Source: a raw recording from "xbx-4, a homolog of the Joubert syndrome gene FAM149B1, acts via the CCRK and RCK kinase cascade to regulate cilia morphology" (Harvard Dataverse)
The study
The authors study XBX-4, the worm homolog of the Joubert syndrome protein FAM149B1, in sensory cilia. The deposit holds time-lapses of GFP-tagged XBX-4 in AWA, amphid (head) and phasmid (tail) cilia, in wild type and in mutants of dyf-18 (the CCRK kinase), for kymographs and particle velocities. All recordings are included, also those filed as not moving or discarded, so movement should not be assumed.

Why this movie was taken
It is one of the wild-type phasmid recordings. It shows the tail of a live worm; grey is XBX-4::GFP, expressed from the xbx-4 promoter (promoter and tag order inferred from the file name). Dendrites and tissue autofluorescence may also appear; nothing is labelled in the frames. Single plane, one channel (488 nm), 512 x 512 px, 0.133 µm per pixel; 364 frames, 0.301 s apart, 0 to 109.2 s. No stimulus is recorded; age, immobilisation and body orientation are unknown. Lightly smoothed, fixed contrast with gamma 0.5 (bright spots may clip), no bleach correction. The stack was probably motion-aligned, so shifting black edges and whole-image jumps can be artefacts.

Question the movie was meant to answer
Where is XBX-4::GFP in wild-type phasmid cilia, and do any particles move along them, in which direction and how fast?

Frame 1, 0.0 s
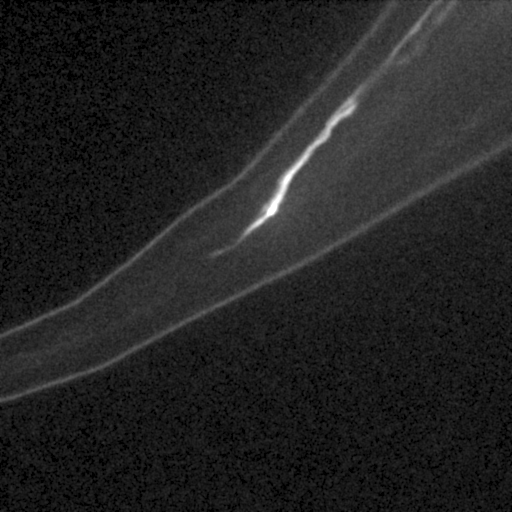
The subject is the paired phasmid sensory neurons, PHA and PHB, whose dendrites run posteriorly and end in cilia that reach the outside through a channel made by sheath and socket glia. In C. elegans cilia generally, kinesin-II and OSM-3 carry IFT trains toward the tip at roughly 0.7 to 1.3 µm/s and dynein returns them. The experiment asks whether XBX-4 travels with such trains, is anchored, or simply diffuses. At 0.3 s per frame, IFT-like motion would be resolvable, but a single frame cannot show it.

XBX-4::GFP is now concentrated along a slender neuronal process inside the tapering tail. Fainter, dendrite-like strands enter from the anterior, and the bright process narrows and dims toward its posterior end, presumably the ciliary tip side. Published phasmid cilia are about 8 µm long, whereas this bright stretch exceeds 20 µm at the stated scale, so it probably includes distal dendrite. The intense knot about 10 µm from the end could mark the ciliary base, or simply overlap of PHA and PHB; without a transition-zone marker this stays open. Local doubling of the line suggests two adjacent processes. XBX-4 therefore starts as a continuous pool, strongest around and anterior to the knot, and weaker distally, with no clearly separate particles.

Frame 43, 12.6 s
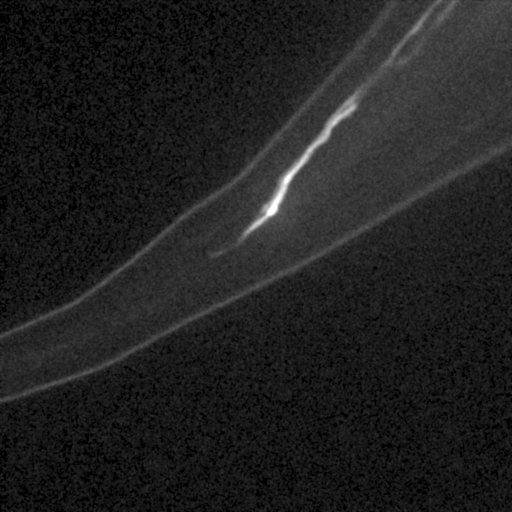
XBX-4 stays in a steady overall distribution along the phasmid process over these 12.6 s. The knot, the bright stretch anterior to it and the faint distal end all keep their positions and rank of brightness, so there is no net redistribution toward the tip or back to the dendrite. That fits a pool that is largely retained, but it also fits one that turns over while supply balances loss; a constant profile cannot separate the two.

Near the end of the interval a small excess of XBX-4 does move. From about 10 s it leaves the posterior side of the knot and advances tipward through the next 2 to 3 µm at about 1 µm/s. That is in the range of kinesin-2-driven IFT, so some XBX-4 is probably carried with trains, although no IFT marker is present. One weak streak is thin evidence, and earlier in the interval neither direction stands out. The bright stretch dims only about 6%, as bleaching would give. The tip end of the distal strand loses about 30% and looks broken and slightly hooked, so it is probably also drifting out of focus.

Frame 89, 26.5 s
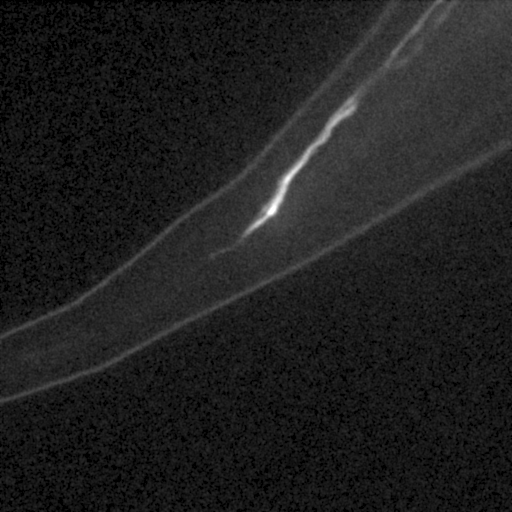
XBX-4 now moves tipward in separate small packets within an otherwise unchanged pool. In the roughly 4 µm just behind the knot, two parallel streaks of brighter XBX-4, one setting out at about 12 to 13 s and the next at about 15 s, advance toward the tip at about 0.8 to 1.15 µm/s. No matching return movement is resolved. This speed fits anterograde IFT, which in phasmid cilia rises from about 0.5 to more than 1 µm/s along the cilium (PMC9300729), so XBX-4 probably travels with trains here. Movement beginning behind the knot also supports placing the ciliary base near the knot.

The anterior limit of the bright stretch, about 18 µm in front of the knot, does not move. There the signal drops abruptly, with a small fork, to the fainter dendrite-like strands, and the step has not blurred. XBX-4 may be bound or confined here, but a wider process, overlapping PHA and PHB, or a dendrite leaving focus could also maintain the step. The bright stretch has lost about a quarter of its starting signal, which fits bleaching. The tip end of the distal strand has lost about half, so defocus probably adds to its fading.

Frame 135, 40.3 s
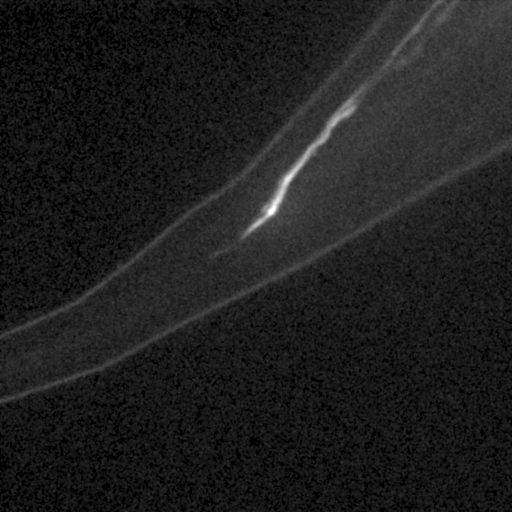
XBX-4 keeps the same layout in the phasmid process at 40.3 s, while a weaker tipward flow continues behind the knot. Brightness fluctuations there still travel toward the tip more than back, at roughly 1 µm/s, with one faint streak at about 29 to 31 s, but no packet is as distinct as those of the previous interval. The knot, the bright stretch and the step at its anterior fork all hold position, so this traffic is small compared with the standing pool, or balanced by return that is not resolved.

The posterior side shows a second stable transition: about 5 µm beyond the knot, XBX-4 drops to a faint strand of roughly another 5 µm, whose visibility flickers but does not progressively fill. If the knot is the ciliary base, this could be the change from the doublet-microtubule middle segment to the thinner, singlet distal segment, with XBX-4 mostly excluded from the latter or unloaded before it. One of two overlapping cilia ending or leaving focus would look similar. The moving XBX-4 is followed only up to this drop; beyond it the signal is too weak to tell.

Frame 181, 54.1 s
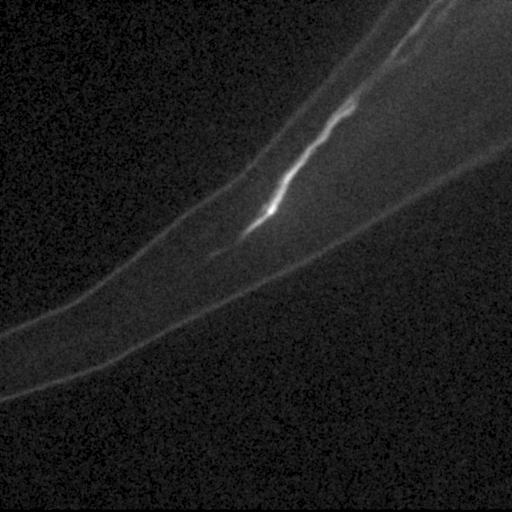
XBX-4 shows its clearest transport so far. From about 44 s a bright packet gathers just behind the knot, then leaves tipward at about 0.8 to 1 µm/s and reaches the posterior end of the bright segment by about 47.5 s. A second packet follows along the same path from about 47 to 51 s at a similar speed. This fits anterograde IFT cargo starting from a ciliary base near the knot, where IFT components are known to pause before departing (PMC11043347); XBX-4's own link to trains is inferred from speed and direction. No comparable packets return, although weak retrograde trains could be missed.

The standing pool is unchanged in shape: the knot, the step at the anterior fork and the drop about 5 µm behind the knot all stay put, with no net loading of the tip. Within the faint distal strand, a slightly stronger patch near the end stays at the same place, so it is not one of the travelling packets.

Anterior to the fork, two fainter strands converge about 8 µm ahead of it. They are probably the PHA and PHB dendrites coming together, which strengthens the idea that the bright stretch includes two overlapping processes. They dim along with it, so nothing shows XBX-4 entering them.

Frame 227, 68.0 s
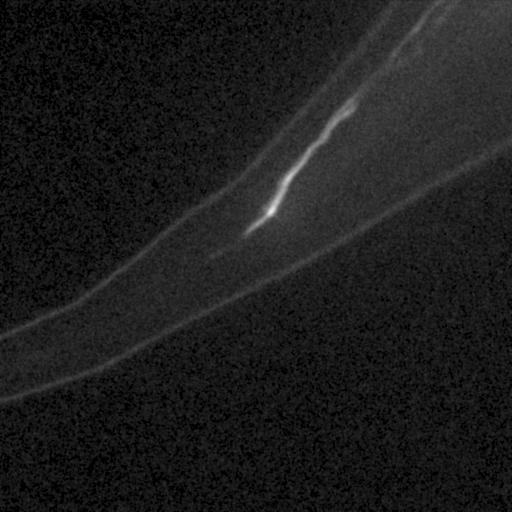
XBX-4 traffic is no longer resolved between 54 and 68.0 s: behind the knot, brightness fluctuations move tipward no more than back, and no packet can be followed. The standing pool keeps its layout, with the anterior fork, the bright stretch and the drop behind the knot in place, and the faint distal strand flickering at a fixed site without filling.

The whole labelled process dims together. The knot, the bright stretch and the segment behind it each lose about a fifth to a quarter, so XBX-4 has not moved from one part to another. The two presumed dendrites fade as well, and the body wall blurs while its bend stays where it was. The tail has therefore probably drifted slightly out of the focal plane, on top of bleaching. Weaker signal also makes small packets harder to see, so the missing traffic could reflect poorer detection as well as a real pause. Binding and steady exchange remain indistinguishable for the bulk of the pool.

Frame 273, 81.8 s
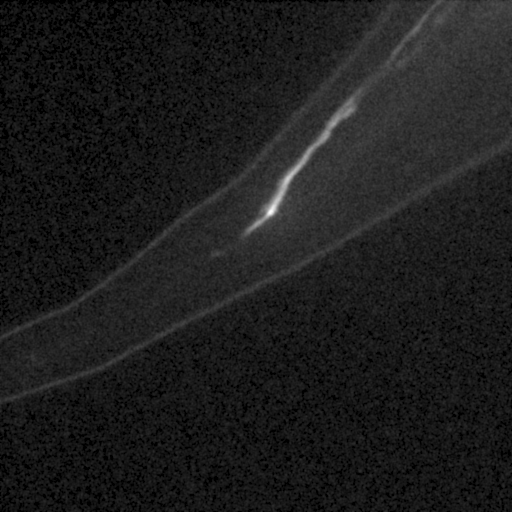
XBX-4 appears to recover along the whole phasmid process, but this is the tail returning to focus rather than new protein. Between about 69.5 and 72 s the bright stretch gains roughly a third, and the knot and the presumed dendrites brighten with it, while the surrounding tissue stays constant and the body wall sharpens without moving. Rapid arrival of XBX-4 in every part at once is implausible. The recovery shows that much of the earlier loss was defocus, and slow dimming then resumes. The step at the anterior fork, the knot and the drop behind it all keep their places.

At the distal strand, XBX-4 near its end resolves into a short patch, roughly 4 to 5 µm beyond the bright segment and over twice as bright as the gap before it. It stays at one site, which favours a small stationary pool near the presumed tip over random noise or one travelling particle. Tip-retained protein could do this, but so could a short length of the second cilium lying in the focal plane.

Behind the knot, no direction of movement predominates and no packet can be followed, so transport is either sparse or below detection here.

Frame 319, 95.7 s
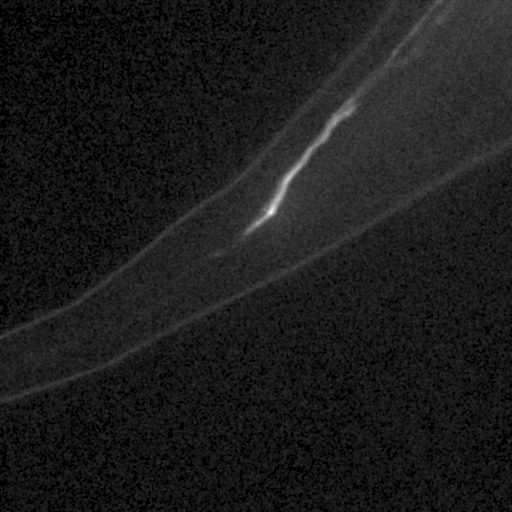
XBX-4 remains mainly a standing pool in the phasmid process at 95.7 s. The anterior fork, the bright stretch, the knot and the drop behind it keep their places. Behind the knot there is at most a slight excess of tipward over reverse movement, and no packet stands out from noise as the signal dims.

The short distal patch stays at one site, varying only in clarity, and on average is about three times as bright as the gap before it. That strengthens the case for a stationary structure, either XBX-4 retained near a ciliary tip or a piece of the second cilium in focus. It lies about 9 µm behind the knot, close to the published phasmid cilium length of about 8 µm (PMC11043347), so a knot at the base and a patch near the tip is plausible. The bright stretch ahead of the knot would then be distal dendrite, which still needs a base marker.

The body wall beside the process keeps its shape and the presumed dendrites keep their width, both only dimming, so nothing here suggests tail movement or XBX-4 redistribution.

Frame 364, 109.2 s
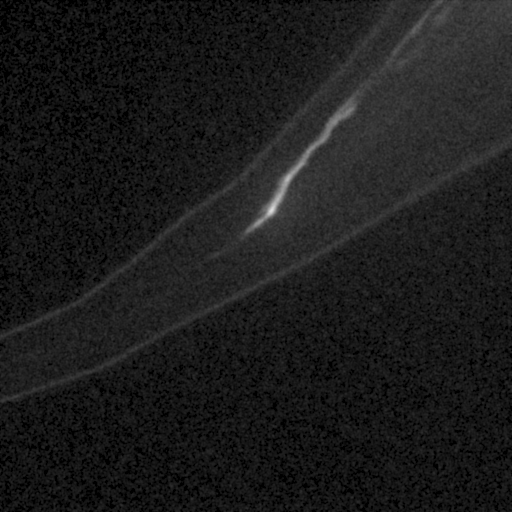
XBX-4 ends the movie with the same overall layout it began with. The anterior fork, the bright stretch, the knot and the drop behind it hold their places. The knot and bright stretch dim together by about 15% over this interval without a gain elsewhere, consistent with bleaching. By the end, the bright stretch keeps about 40% of its starting signal.

Behind the knot, fluctuations again move tipward somewhat more than back, but the signal is now too weak to follow a single packet with confidence. The steady profile is therefore not a sign of immobility: packets left the knot tipward at about 1 µm/s earlier, while the bulk showed no net shift.

At the distal strand, XBX-4 looks like a faint, nearly continuous line in the last moment, reaching about 10 µm beyond the knot. Averaged over the final seconds, however, the patch near its end still stands at the same site, more than twice as bright as the gap before it. A small tip pool, or the best-focused part of one thin, weakly labelled distal segment, both remain possible, and no signal front advances along the strand.

Over 109 s, steady binding and balanced exchange of the bulk pool look alike. A base marker would place the cilium, and an IFT marker would test whether the packets are trains.

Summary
PHA and PHB extend dendrites posteriorly to sensory cilia. In C. elegans cilia generally, kinesins carry IFT trains tipward and dynein returns them; XBX-4 could ride trains, be anchored or diffuse. Here XBX-4::GFP forms a large standing pool from 0 to 109.2 s, with small packets moving tipward through part of it. The pool steps up where faint dendrite-like strands meet a forked boundary, fills a bright stretch of about 18 µm to a knot, drops about 5 µm beyond it, and continues faintly for another 5 µm.

These boundaries held at 26.5, 54.1, 81.8 and 109.2 s, without net loading of the tip. Packets left the knot tipward at about 10 s, 12 to 18 s and 44 to 51 s. A patch near the distal end stayed at one site, varying in clarity. The bright stretch lost about 60% of its signal, mostly through bleaching. A defocus from about 54 s was reversed at 69.5 to 72 s, when the whole process brightened together. The body wall kept its shape. Anchoring and balanced exchange of the bulk would both keep this profile.

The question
The movie answers the question in part. All frames from 0 to 109.2 s place XBX-4::GFP along a phasmid process, strongest from the anterior fork to just beyond the knot and weak in the distal strand. Which part is cilium is unclear without a base marker, because the bright stretch alone exceeds the published cilium length of about 8 µm (PMC11043347). Movement starting behind the knot favours the base being there.

Particles do move. In the 4 to 5 µm behind the knot, XBX-4 travels tipward at about 1 µm/s (roughly 0.8 to 1.15 for the clearest packets), within the range of anterograde IFT in phasmid cilia (PMC9300729). This direction predominates between about 10 and 54 s, is not resolved from 54 to 82 s, and is weak afterwards as signal fades. Return movement is not resolved; retrograde packets as strong and frequent as the tipward ones should have shown, but weaker ones would be missed. No transport could be established within the bright stretch, where the pool masks it, or in the faint distal strand. Two other wild-type recordings also show tipward movement behind the knot, at about 0.9 and 0.5 µm/s.

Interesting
1. XBX-4 steps sharply at the fork and stays stepped for 109 s. The fork could be paired ciliary bases, an edge of dendritic retention, or a change in process width or overlap. The step is clear; its cause is uncertain. Transition-zone and membrane markers, a free-GFP control and FRAP across the fork would separate these.

2. XBX-4 packets travel to, but are not seen beyond, the drop into the thin strand. This might reflect unloading or exclusion at a singlet-microtubule distal segment, or one of two cilia ending or leaving focus. I am confident of tipward movement and of the drop, unsure of their connection. Imaging with an IFT marker, labelling PHA and PHB separately, would test it. In one dyf-18 recording XBX-4 also moves tipward behind the bright swelling, but at only about 0.2 µm/s, which suggests that CCRK affects its transport; more animals are needed.

3. The knot remains the brightest site although it dims, and the clearest packet gathered just behind it before leaving. It could be a basal store feeding transport or simply overlapping processes. Confidence in accumulation is low. A base marker and intensity normalised to a volume marker would test accumulation; photobleaching the knot would reveal exchange.

